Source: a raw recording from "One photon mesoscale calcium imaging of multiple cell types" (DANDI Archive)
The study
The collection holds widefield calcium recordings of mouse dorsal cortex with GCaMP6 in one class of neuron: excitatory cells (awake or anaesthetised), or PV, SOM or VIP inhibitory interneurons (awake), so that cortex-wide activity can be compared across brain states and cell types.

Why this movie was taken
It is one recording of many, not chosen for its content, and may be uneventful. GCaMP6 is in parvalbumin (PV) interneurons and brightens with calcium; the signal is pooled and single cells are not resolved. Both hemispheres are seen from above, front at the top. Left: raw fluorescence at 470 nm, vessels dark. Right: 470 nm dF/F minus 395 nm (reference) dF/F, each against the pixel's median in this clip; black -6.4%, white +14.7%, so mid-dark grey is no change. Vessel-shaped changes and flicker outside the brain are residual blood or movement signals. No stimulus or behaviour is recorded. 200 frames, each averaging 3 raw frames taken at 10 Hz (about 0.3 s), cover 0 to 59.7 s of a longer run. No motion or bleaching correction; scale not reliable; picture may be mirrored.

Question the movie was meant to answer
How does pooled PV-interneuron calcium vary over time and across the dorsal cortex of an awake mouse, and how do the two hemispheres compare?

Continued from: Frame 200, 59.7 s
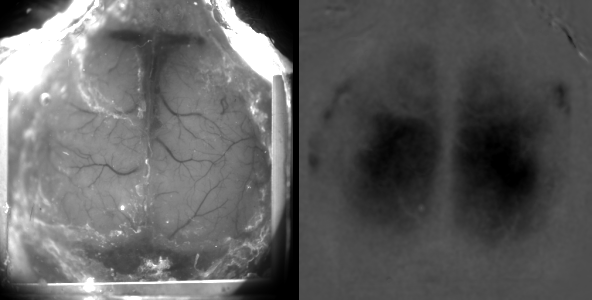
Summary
PV interneurons inhibit nearby pyramidal cells and, in other work, receive the same thalamic and cortical excitation (PMC10167893), so their pooled calcium probably tracks regional drive. From 0 to about 28 s, activity moved repeatedly between frontal-anterolateral areas (about 2.1, 4.8, 10.5, 13.5 and 23.7 s) and medial somatosensory-parietal cortex (8.7, 15.3, 16.8, 25.8 and 28.5 s). Switches took under about a second. Opposition was not obligatory: both territories fell together at 16.2 s and were active together at 25.8 s.

A one-sided focus appeared at 29.1 s, and medial and posterior cortex joined on both sides at 30.3-30.6 and 31.5 s. Medial somatosensory-parietal populations then stayed active, up to about 14% above the median, with several surges until about 45 s, perhaps during sustained movement. By 46.2 s most dorsal cortex lay below its median. This lull eased near 50.1, 54.6 and 57.6 s, with frontal foci active around it at 53.4-54.0 s, but it returned and was deep in somatosensory cortex at 59.7 s. Movement was not recorded, and blood signal shapes amplitudes.

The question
The movie answers it partly. Pooled PV calcium varies by region, with brief bouts of about a second, one bout of roughly 14 s and lulls of several seconds. Medial somatosensory-parietal cortex changes most (about -6 to +14%), while frontal areas stay within about 6% and often follow a different course (0.0, 16.2, 31.5, 46.2 and 59.7 s).

The hemispheres usually change together, within about a frame or two: the two medial cores correlate at 0.98 overall and 0.86 before 28 s. Their strength and shape still differ. They nearly match at 28.5 s, but not at 25.8 or 29.4 s, and the dominant side can switch. Comparing the raw and corrected panels shows that the reference falls 3-5% in the cores during the long bout, so correction enlarges that bout, and that it creates much of some small early lulls (for example 17.4-18.6 s). A median set by this clip further limits claims about true amplitude. One animal and one minute cannot show what is typical.

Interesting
1. Frontal and medial somatosensory PV populations sometimes oppose each other until about 28 s. Networks may exchange excitatory drive as behaviour changes. Confidence is high for single switches (8.7 and 28.5 s), but low that opposition is a rule: the overall correlation is only about -0.2, no stronger than chance for signals this slow. Correlate regional traces across whole runs with face and limb video, and compare mice with GCaMP6 in excitatory cells.

2. A focus near forelimb somatosensory cortex lasts from 29.1 to 31.2 s without a comparable partner, peaking near 5%, before activity becomes bilateral. It could reflect one-sided sensory input. Confidence is fairly high that it is asymmetric, low on its source. Track each paw, map forelimb responses by touch, and silence callosal input.

3. A deep lull follows the long bout and lasts, with partial recoveries, to the end. It could mean withdrawn drive or an arousal change; delayed blood inflow is less likely, because raw fluorescence falls 5-9% while the reference is recovering. Confidence is moderate that neurons contribute, because the raw signal drops again within 0.6 s at 51.0 s. Another awake PV mouse in the collection shows a similar central bout followed by a signal about 3% lower than before. Record PV spikes and pupil size, measure haemoglobin with added wavelengths, and repeat in mice expressing calcium-insensitive GFP, whose fluorescence also changes with running (PMC12119086).

